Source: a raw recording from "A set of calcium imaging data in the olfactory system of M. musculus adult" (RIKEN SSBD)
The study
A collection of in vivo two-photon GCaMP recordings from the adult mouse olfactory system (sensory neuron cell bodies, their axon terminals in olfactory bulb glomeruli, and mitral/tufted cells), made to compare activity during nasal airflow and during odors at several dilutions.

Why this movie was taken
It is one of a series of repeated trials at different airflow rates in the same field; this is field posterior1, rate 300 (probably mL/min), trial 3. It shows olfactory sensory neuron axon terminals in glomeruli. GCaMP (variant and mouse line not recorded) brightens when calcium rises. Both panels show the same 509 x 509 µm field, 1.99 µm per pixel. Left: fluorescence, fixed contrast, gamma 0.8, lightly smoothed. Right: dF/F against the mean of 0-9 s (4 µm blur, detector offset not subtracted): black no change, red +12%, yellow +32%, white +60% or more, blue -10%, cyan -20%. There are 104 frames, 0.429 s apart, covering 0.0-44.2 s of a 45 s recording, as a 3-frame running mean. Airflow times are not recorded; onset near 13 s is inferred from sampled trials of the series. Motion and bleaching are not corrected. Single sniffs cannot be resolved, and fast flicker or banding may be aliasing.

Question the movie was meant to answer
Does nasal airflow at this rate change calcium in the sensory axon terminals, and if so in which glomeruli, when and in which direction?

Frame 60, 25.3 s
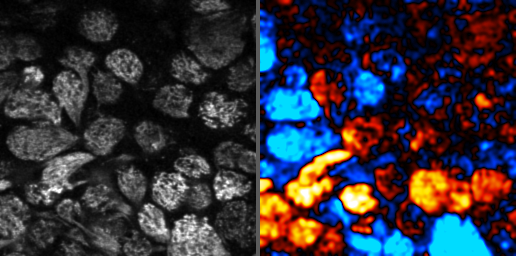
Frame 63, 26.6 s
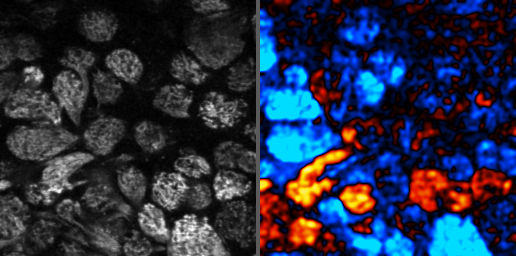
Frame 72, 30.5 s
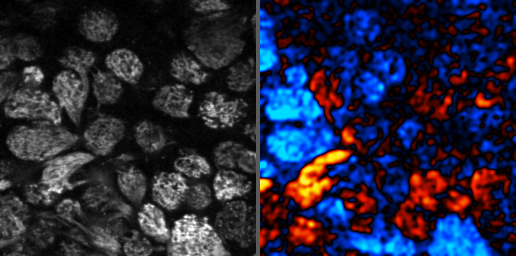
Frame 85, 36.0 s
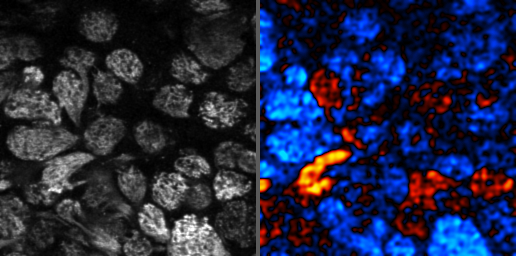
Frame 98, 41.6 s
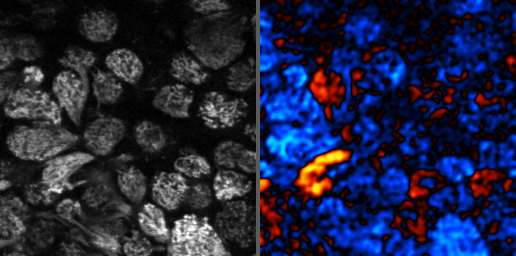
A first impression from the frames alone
Two neighbouring profiles hold a calcium plateau for about 20 s after airflow ends, while all other excited glomeruli decay. Seen: after the shared decline from 23.6-24.0 s, the streaky glomerulus falls to just over +20% by about 30 s, with parts above +30%, then barely falls to 44.2 s, while the strong dim glomerulus beside it returns to baseline. The small edge profile keeps the same time course. Established: calcium extrusion and GCaMP unbinding take at most a few seconds, so a flat plateau needs continued calcium entry or a raised set point. Inference: this looks more like a switch to a second stable level than slow decay. It could come from persistent firing in one receptor population (prolonged cAMP/chloride transduction, retained odor in mucus) or from lasting release from presynaptic inhibition. The matched time course of the two profiles suggests one receptor type split over two glomeruli, or one axon tract serving both. The notes report recurrence in three other trials at this rate but not in one at rate 50.

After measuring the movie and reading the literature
One glomerulus stays partly on after airflow stops
In one field of one mouse, after what looks like ten seconds of airflow, the nerve endings in one smell-processing unit fall to about two-fifths of their brightness response and then stay level for the 16 seconds left in the recording, in four of four repeats, but a small shift of focus has not been ruled out and the cause is untested.

The needed tests that cannot be run here come first: no z-stack or red reference, no breathing or valve record, no evoked clearance time, no filtered air. The cause is therefore untested, and a focus change is unlikely but not excluded.

Airflow seems to run from about 13.3 to 23.6 s. The streaky tapered glomerulus then falls from +0.59 to +0.21 in about 4 s and stays: +0.19 at 35 s, +0.21 at 43 s. This holds in 4 of 4 trials at rate 300, with a later raw fall of 0.000 +/- 0.032. A strong neighbour returns to zero on the same measure. The plateau is small in one of one trial at 200, in a different plane, and absent in one of one at 50.

Two parts of the claim fail. The edge profile is flat in 0 of 4 trials; it decays steadily with a time constant near 24 s. And the plateau is not unique: in a census of 18 excited segments, only the streaky one keeps at least +0.2 in every trial, but 4 keep more than +0.1, and (71,92) and (14,225) are also flat. The automatic streaky segment, which includes a small decaying neighbour, does fall by 0.049 +/- 0.022; flatness belongs to the hand-drawn profile.

Could imaging make this? A 3-frame mean cannot create a 16 s level, and neither can bleaching or the measured in-plane drift, which predicts at most 0.3% at rate 300. A single plane could, through axial shift. The airflow pattern explains 89-95% of the late pattern, but baseline differences between trials, standing in for focus, with shift gradients explain 71-80%, and can change brightness by up to 19%. Those differences span several micrometres and include calcium differences; drift within a trial is about 0.6 um laterally. I put focus at about 15%.

If it is calcium, a fast fall followed by a flat level argues against slow clearance alone (inference). Continued entry fits best, at about 50%: persisting receptor firing or retained odor, with altered breathing as a possible source of drive. Released presynaptic inhibition remains possible. It does not resemble a switch: the retained fraction is 0.38-0.46 at 300 and 0.41 at 200, reference-dependent up to 0.73, and later baselines mostly reset.

The nearest paper I opened describes prolonged calcium in fly receptor axons after 10 s odors; long post-odor activity in mouse bulb was seen in mitral/tufted dendrites. What is left as new is a flat remainder after airflow in one mouse glomerulus. The probable source paper could not be read.

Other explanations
1. Axial shift after airflow. For: lateral shift of 0.2-0.3 px begins with airflow and persists; stand-ins for focus explain 71-80% of the pattern and change the ROI mean by up to 0.19 dF/F, close to the 0.22-0.30 plateau; structure is tapered. Against: those differences arise across positions up to about 2.8 px (5.5 um) apart, while drift within a trial is about 0.6 um; the response pattern predicts the plateau better; touching glomeruli do not brighten. About 15%, raised from my first estimate.
2. Slow clearance or buffer peculiar to these axons. For: the edge profile and (170,190) decay over 14-24 s. Against: flat after a sharp corner. About 10% for streaky; the leading account of the edge profile.
3. Loss of presynaptic inhibition or a raised set point in terminals. For: other glomeruli stay suppressed for the same period. Against: their suppression partly recovers (half-recovery 4-15 s) while the plateau is flat. About 15%.
4. Changed breathing or residual airflow after about 23.6 s. Against: strong responders return to zero. Not testable here; about 10% alone, and it could supply the drive in the best reading.
5. Bleaching or choice of reference: rejected as the source, since raw and five references all show the level; the exact slope does depend on the reference.

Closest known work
Nearest: PMC5960692 (passages opened), Drosophila: calcium in ORN axons and later layers outlasts a 10 s odor, with an explicit 'prolonged' class. Same: sensory-axon calcium outlasting a 10 s stimulus. Differs: fly and odor. Left as new: a flat remainder after airflow in a mouse glomerulus.
PMC13066794 (passages opened): long post-odor activity in mouse bulb and locust; mitral/tufted dendrites with an inverted OFF pattern, whereas here the late pattern matches ON and is presynaptic.
PMC13116878 (passages opened): glomerulus-specific basal activity kept up partly by airflow-driven OSN firing; fits a set point, no post-airflow plateau in the passages read.
PMC12506969 (passages opened): bulb interneuron responses grade with airflow and return to baseline; other cells.
PMC6768483 (passages opened): flow and pressure alter glomerular signals; a few lateral glomeruli respond after odor delivery, not a held remainder.
PMC8085013 (passages opened): persisting calcium fluctuations in OSN cilia after a 1 s odor pulse.
PMC4585128, PMC7335155 (passages opened): nothing like it in the passages read.
PMC6581506 (Drosophila ORN terminals, sustained calcium): abstract only.

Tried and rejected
Twin time course of the two profiles (0 of 4 trials), which removes support for a split receptor or shared tract. Two-state switch (graded, mostly resets). Exclusive to two profiles (census). Lateral motion, clipping, bleaching, duplicate frames as sole cause. Residual calcium decaying in the next baseline: slopes -0.003 to -0.095 per 10 s at rate 300, similar in other glomeruli, inconclusive. Separating focus from calcium by spatial pattern: inconclusive. My earlier statement that trial-to-trial repositioning changes this ROI by no more than 16% was too low: up to 19% after registration.

